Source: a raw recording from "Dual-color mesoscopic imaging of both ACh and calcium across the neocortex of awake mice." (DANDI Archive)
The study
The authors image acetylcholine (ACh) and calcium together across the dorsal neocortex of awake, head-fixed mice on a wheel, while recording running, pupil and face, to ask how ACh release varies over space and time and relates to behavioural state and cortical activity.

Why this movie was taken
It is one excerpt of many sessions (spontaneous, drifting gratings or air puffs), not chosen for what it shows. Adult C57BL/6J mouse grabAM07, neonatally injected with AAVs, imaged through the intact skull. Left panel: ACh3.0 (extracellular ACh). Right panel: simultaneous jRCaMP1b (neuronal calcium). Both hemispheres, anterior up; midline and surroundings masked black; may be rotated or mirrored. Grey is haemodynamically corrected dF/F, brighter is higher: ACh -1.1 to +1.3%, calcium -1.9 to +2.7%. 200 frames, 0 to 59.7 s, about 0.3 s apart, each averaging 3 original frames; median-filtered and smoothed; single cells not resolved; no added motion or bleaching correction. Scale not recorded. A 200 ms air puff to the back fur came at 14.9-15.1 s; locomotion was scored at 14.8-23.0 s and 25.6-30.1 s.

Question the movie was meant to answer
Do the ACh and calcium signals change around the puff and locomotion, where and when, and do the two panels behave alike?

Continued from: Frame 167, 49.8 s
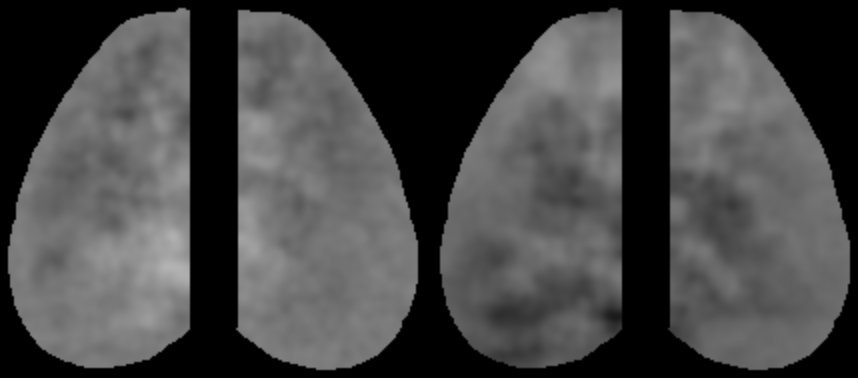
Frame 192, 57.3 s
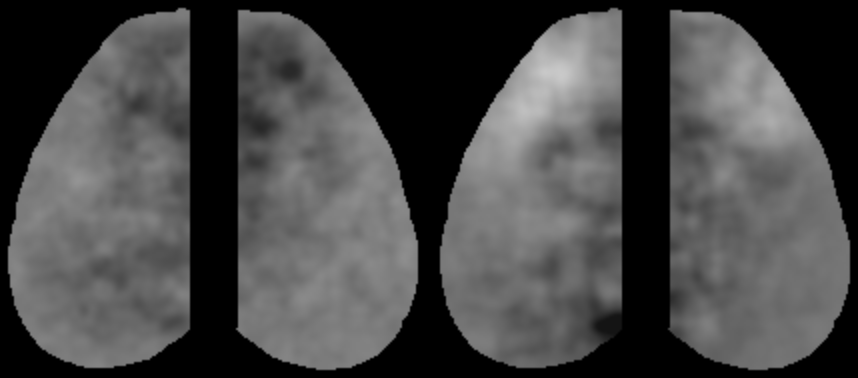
Frontolateral neurons fire in a series of short, paired bursts while cholinergic tone beside them stays low. Their calcium rises in both hemispheres at 52.8-53.1, 54.3, 56.1 and 57.3 s, falling between, with the last the strongest and one side usually stronger. This is probably anterolateral motor and adjoining face or forelimb sensorimotor cortex, linked by callosal or shared thalamic input; repeated orofacial movements could drive it, but no locomotion is scored. Medial-central neurons stay mostly low, and the fixed dark spot at the posterior midline is probably venous.

Basal forebrain axons follow another rhythm. After a modest medial and posterior elevation at 51.0 s, ACh3.0 falls to low levels by 54.0 s, including posteriorly in one hemisphere. It partly recovers at 54.6 s, and at 55.2 s a broad bilateral pulse rises through medial-central and posterior cortex, mostly gone within 0.3 s, while the anteromedial trough only weakens. As at 6.6 s, medial calcium barely changes, and the pulse falls between frontolateral bursts. Release and firing are thus separate in both place and time, though so brief a pulse in one panel could include blood-flow or movement error.

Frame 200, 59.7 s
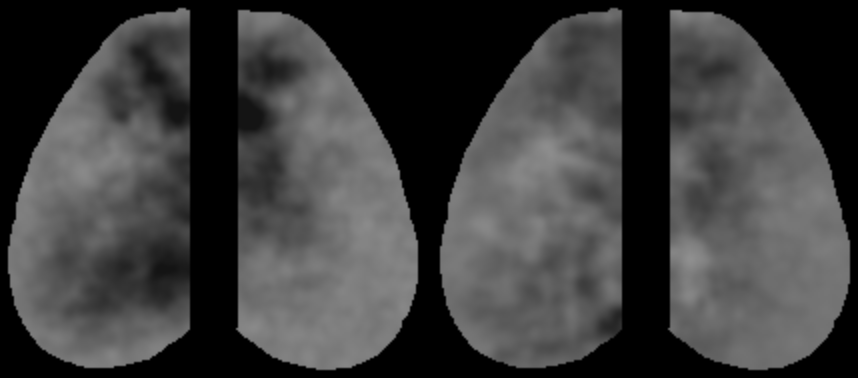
Basal forebrain axons probably withdraw ACh further as the mouse rests, deepening the frontal trough until ACh3.0 reaches the bottom of the range beside the midline in both hemispheres. From 57.9 s posteromedial ACh also sinks in one hemisphere, while the other stays near baseline there. This need not mean one-sided withdrawal, because the quieter posterior cortex has shown weaker changes in both signals throughout the recording, which suggests uneven expression or optics.

Frontolateral neurons end their last burst within one frame, by 57.6 s, leaving weak, mainly one-sided activity at 57.9-58.2 s. That fall is faster than the roughly 0.5 s half-decay of jRCaMP1b in mouse visual cortex (PMC4846379), so movement or blood-flow correction may sharpen these bursts. Calcium then evens out, before frontal and medial activity drops in both hemispheres by 59.4 s; central cortex partly recovers by 59.7 s. The posterior ACh low has no equally strong calcium match, though blood-volume error remains possible.

Overall, the puff and running onset recruited both signals medially and frontal ACh stayed raised through both runs, but brief ACh pulses also arose without scored running, some with little calcium.

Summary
Basal forebrain axons supply the dorsal neocortex with acetylcholine, which cholinesterase then clears; ACh3.0 reports the balance, while jRCaMP1b reports pooled local neuronal activity. At rest, cholinergic tone was usually lowest in anteromedial, probably motor, cortex of both hemispheres (0.0, 14.7, 45.3 s). Brief ACh pulses interrupted it at 6.6 s, with almost no medial calcium change, and at 10.8-11.4 s, with medial calcium. At 15.0 s, puff and running onset raised both signals medially. Both reached the top of the display at 15.3 s; calcium surged again at 16.2-17.4 s and at 19.8 s, while ACh fell to a lower, raised tone. Both stepped up again as the second run began (25.8-26.1 s). Frontal ACh stayed raised through both runs and the pause between them, then sank below baseline by 33.0 s as the pupil narrowed. During later rest, ACh pulsed at 36.9, 49.2 and 55.2 s and weakly at 44.4 s, calcium fell into lulls at 36.0 and 40-42 s, and frontolateral neurons fired in short bilateral bursts at 47.7 s and between 52.8 and 57.3 s over low frontal ACh. The trough was deep again at 59.7 s.

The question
Both signals clearly change around the puff and locomotion. They rise between 14.7 and 15.0 s, mainly in medial cortex of both hemispheres, with ACh strongest farther forward than calcium, and again within 0.3 s at 25.8 s, when running restarts without a puff. Medial calcium comes in bursts and can fall mid-run (19.2, 27.6 s), whereas frontal ACh stays above its resting level until about 2 s after the second run. They do not behave alike: frontal ACh is high over low calcium at 22.8 s, and frontolateral calcium is high beside low ACh at 57.3 s. Here touch and running onset coincide. In two other mice of the dataset, the same puff without scored running raised both signals medially within the same frame, so touch or startle can suffice; medial calcium fell back in about 1-2 s, and ACh in about 1 s in one mouse and several seconds in the other. Pulses without scored running (6.6, 10.8, 36.9, 49.2, 55.2 s) show that neither event is necessary. Residual movement or blood-volume error remains possible.

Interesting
First, anteromedial ACh swings from a resting trough to a tone held through running and the pause between runs. This fits cholinergic axons that stay active while mice walk and the pupil is wide (PMC5105162), perhaps most strongly in frontal cortex. I am fairly confident of the pattern, less of its cause; image axonal calcium there and repeat with a mutant, non-binding sensor.

Second, ACh pulses at rest come with medial calcium (10.8, 36.9 s) or with little (6.6, 49.2, 55.2 s). They could mark micro-arousals: in other work cortical ACh rises sharply after facial twitches, and GFP controls do not (PMC13251989). Confidence is moderate, because falls within 0.3-0.6 s look steep for sensor unbinding. Align pulses with face video, pupil and brain-motion estimates, and ask whether those with calcium carry larger movements.

Third, frontolateral neurons of both hemispheres fire in repeated brief bursts during quiet rest, with no matching ACh pulse. Orofacial movement is a likely cause, but their one-frame falls outpace jRCaMP1b decay, so confidence is low; test against face video. One-sided posterior ACh lows, by contrast, are probably not independent release: in all three recordings of this mouse examined the same hemisphere gives weaker posterior changes in both signals, unlike in two other mice, which points to expression or optics.

